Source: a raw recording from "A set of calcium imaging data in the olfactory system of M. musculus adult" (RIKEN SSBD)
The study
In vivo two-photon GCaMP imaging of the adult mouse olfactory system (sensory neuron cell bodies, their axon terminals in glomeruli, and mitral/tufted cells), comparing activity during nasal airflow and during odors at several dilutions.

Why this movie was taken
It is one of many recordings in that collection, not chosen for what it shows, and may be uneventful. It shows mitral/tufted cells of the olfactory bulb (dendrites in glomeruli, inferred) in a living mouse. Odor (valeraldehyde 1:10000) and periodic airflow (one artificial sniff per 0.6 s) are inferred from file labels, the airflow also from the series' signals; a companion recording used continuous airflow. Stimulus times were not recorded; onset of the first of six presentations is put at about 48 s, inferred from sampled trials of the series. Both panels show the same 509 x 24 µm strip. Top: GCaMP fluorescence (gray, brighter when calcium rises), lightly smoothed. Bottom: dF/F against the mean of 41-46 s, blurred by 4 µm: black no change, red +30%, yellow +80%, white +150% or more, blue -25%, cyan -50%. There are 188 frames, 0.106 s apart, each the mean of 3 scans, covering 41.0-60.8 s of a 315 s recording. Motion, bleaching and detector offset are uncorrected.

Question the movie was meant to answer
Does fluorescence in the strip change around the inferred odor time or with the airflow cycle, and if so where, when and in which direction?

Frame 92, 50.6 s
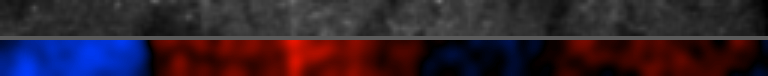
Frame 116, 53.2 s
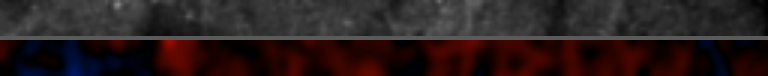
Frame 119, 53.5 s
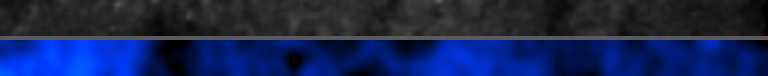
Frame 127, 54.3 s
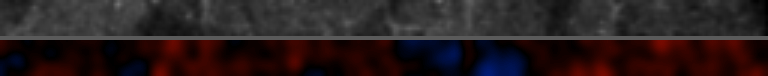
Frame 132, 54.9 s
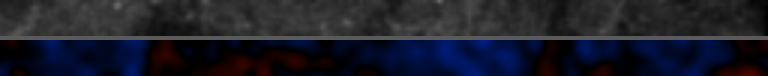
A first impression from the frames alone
Tufts excited by the odor then sit below their pre-odor level for about five seconds, while neighbors across the gap do not. The frames show the end tufts peaking near +90%, then averaging 10 to 15% low until about 55.5 s, with a sharp border against raised neuropil. Lowered peaks and troughs (about +15% to the mean, about -20% to -30%) fit a gain reduction of roughly 0.87 or a similar subtraction equally well. Inference: lateral inhibition, adaptation or presynaptic inhibition of sensory terminals, or reduced input. A non-neural alternative the notes did not consider is odor-evoked dilation of an overlying vessel, which would dim this territory by absorption over seconds. Bursts followed by suppression are known in mitral/tufted cells; the duration and confinement are the points of interest.

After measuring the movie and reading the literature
One glomerulus goes quiet after an odor
After a roughly one-second smell response in a mouse's olfactory bulb, one of the four neighboring units in view dropped clearly below its earlier calcium level in both recordings (one odor presentation each), for four to five seconds when air was pulsed like sniffs and about one second when air flowed steadily; the cause was not tested, but reduced sensory drive or inhibition after excitation is the ordinary explanation.

The narrow strip crosses four territories about 100 um wide, probably four glomeruli. All brighten at the presumed odor time, and all follow the artificial sniffs before it. The leftmost, with a moderate odor response, is below its earlier level about 1.2 s after its rise, while its neighbor is still more than twice its own. Averaged over sniffs it stays about 20% low in the gray display, about 12% in color, until about 55.5 s. The observation is real: 1 of 4 territories, in 2 of 2 movies.

Four things narrow it. First, the recording drifts down. Four ways of treating this leave the dip at -9.6 to -18.7% over 51.2-55.4 s; the linear version is -13.4+/-1.8%, against at most 2.3% in equally long pre-odor stretches. Second, the third territory, with a similar odor peak, also dips (-7.2+/-1.9%). Third, across columns, stronger odor responses go with higher later levels, even without the left territory (r=0.65 and 0.86), so slow residual calcium may hide a dip in the neighbors. 'Neighbors do not' is true of the pixels but does not show that they were spared. Fourth, sniff amplitude falls in all four territories, so a gain reduction is not special to this one.

With continuous airflow the same territory undershoots with the same border, but it is nearly back on its drift line after about 51.2 s (-2.9+/-1.1%; -8.1% if drift is ignored). The odor peaks match (+172% and +169%). However, two other territories are also 7-8% lower in the periodic movie than in the continuous one, against 10.5% here. The airflow difference may therefore be strip-wide, and it rests on one presentation each.

Could processing make it? Display scaling changes its size, not its sign. Averaging three scans and blurring cannot make a seconds-long drop. The excerpt omits five presentations, which could change the verdict on duration. Lateral motion is at most 0.3 um; axial motion and vessel dimming are not formally excluded, though the quick onset, the edge on the territory border and the repeat argue against both.

The mechanism is untested. The likeliest account is an ordinary biphasic response: excitation, then reduced drive, inhibition or both. The nearest paper opened, PMC8059884, reports such responses in specific glomeruli and usually finds reduced glutamate with suppressed calcium. PMC8578712 finds suppression survives GABA-B block. What remains unmatched is only the multi-second tail and its possible dependence on airflow, and the probable source paper, Iwata and colleagues 2017, could not be read.

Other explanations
Probabilities for the main cause: reduced sensory input or adaptation about 45%, inhibition about 30% (together the 75% neural), vessel about 10%, motion/focus/other artefact about 10%, unknown 5%.
1. Lateral or feedforward inhibition: fits fast onset and adjacency to T2, the strongest responder. PMC8578712 finds suppressive responses persist under GABA-B block, against presynaptic GABA-B as the main source.
2. Masking, which bears on confinement and not on the dip itself (about 60% that it contributes). T2 and R peaked at +400-550%. Across 15-px columns the odor response predicts the level at 53-55.4 s: r=0.74 periodic, 0.89 continuous, and 0.65 and 0.86 without L. M, with a peak like L's, also dips. Neighbors may share the suppression beneath slow residual calcium.
3. Vessel dilation: pure dimming scales mean and modulation together, roughly as in L (0.80 and 0.72), so not excluded. Against: onset about 1.2 s after the rise, edge on the territory border, raised adjacent gap, brief dip under continuous flow.
4. Drift: real, up to half of the raw dip under the most severe model, but it cannot make the early undershoot.
5. Motion or focus: lateral shift at most 0.3 um; a small axial shift is untested.

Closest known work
Nearest, PMC8059884 (passages opened): glutamate onto mitral/tufted dendrites with calcium in mice; pure suppression in 7.2% and biphasic excitation/suppression in 3.5% of glomerulus-odor pairs (glutamate); suppressive calcium usually matched by reduced glutamate. Same: excitation and suppression in specific glomeruli. Differs: suppression scored only from odor onset to 0.5 s after offset; the passages read do not compare pulsed with continuous airflow. Left as new: at most the multi-second tail and its dependence on airflow, on one presentation each.
PMC8578712 (passages opened): suppressive mitral/tufted GCaMP6f responses persist under GABA-B block and vanish with glutamate blockers.
PMC11908152 (passages opened): excitation and suppression in mitral/tufted glomeruli of awake mice across concentrations; not a post-odor undershoot.
PMC13116878 (passages opened): airflow-driven basal activity in glomeruli, some inhibited by odor; supplies a baseline that can be lost.
PMC3610170 (passages opened): sniff-by-sniff habituation of mitral/tufted responses; no undershoot in passages read.
PMC3027679 (passages opened): rat units, continuous flow abolishes respiration-locked rhythm; no post-odor calcium.
PMC8127944 (passages opened): mitral/tufted glomeruli in plumes; nothing matching found.
PMC7335155 (not opened, abstract): antagonism in mouse sensory neurons.

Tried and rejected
Bright puncta as calcium-insensitive markers for a vessel shadow: their excess rose with odor and differed between movies, so not inert. A registration run failed on an argument error and was redone, where one odor-period sub-strip shift was a false match from the changed brightness pattern. A small sniff-phase change after the odor was dropped, since a slight frequency error would give it. Subtraction versus scaling: not separable. Airflow dependence as a property of L alone: not supported, because T2 and R differ in the same direction.

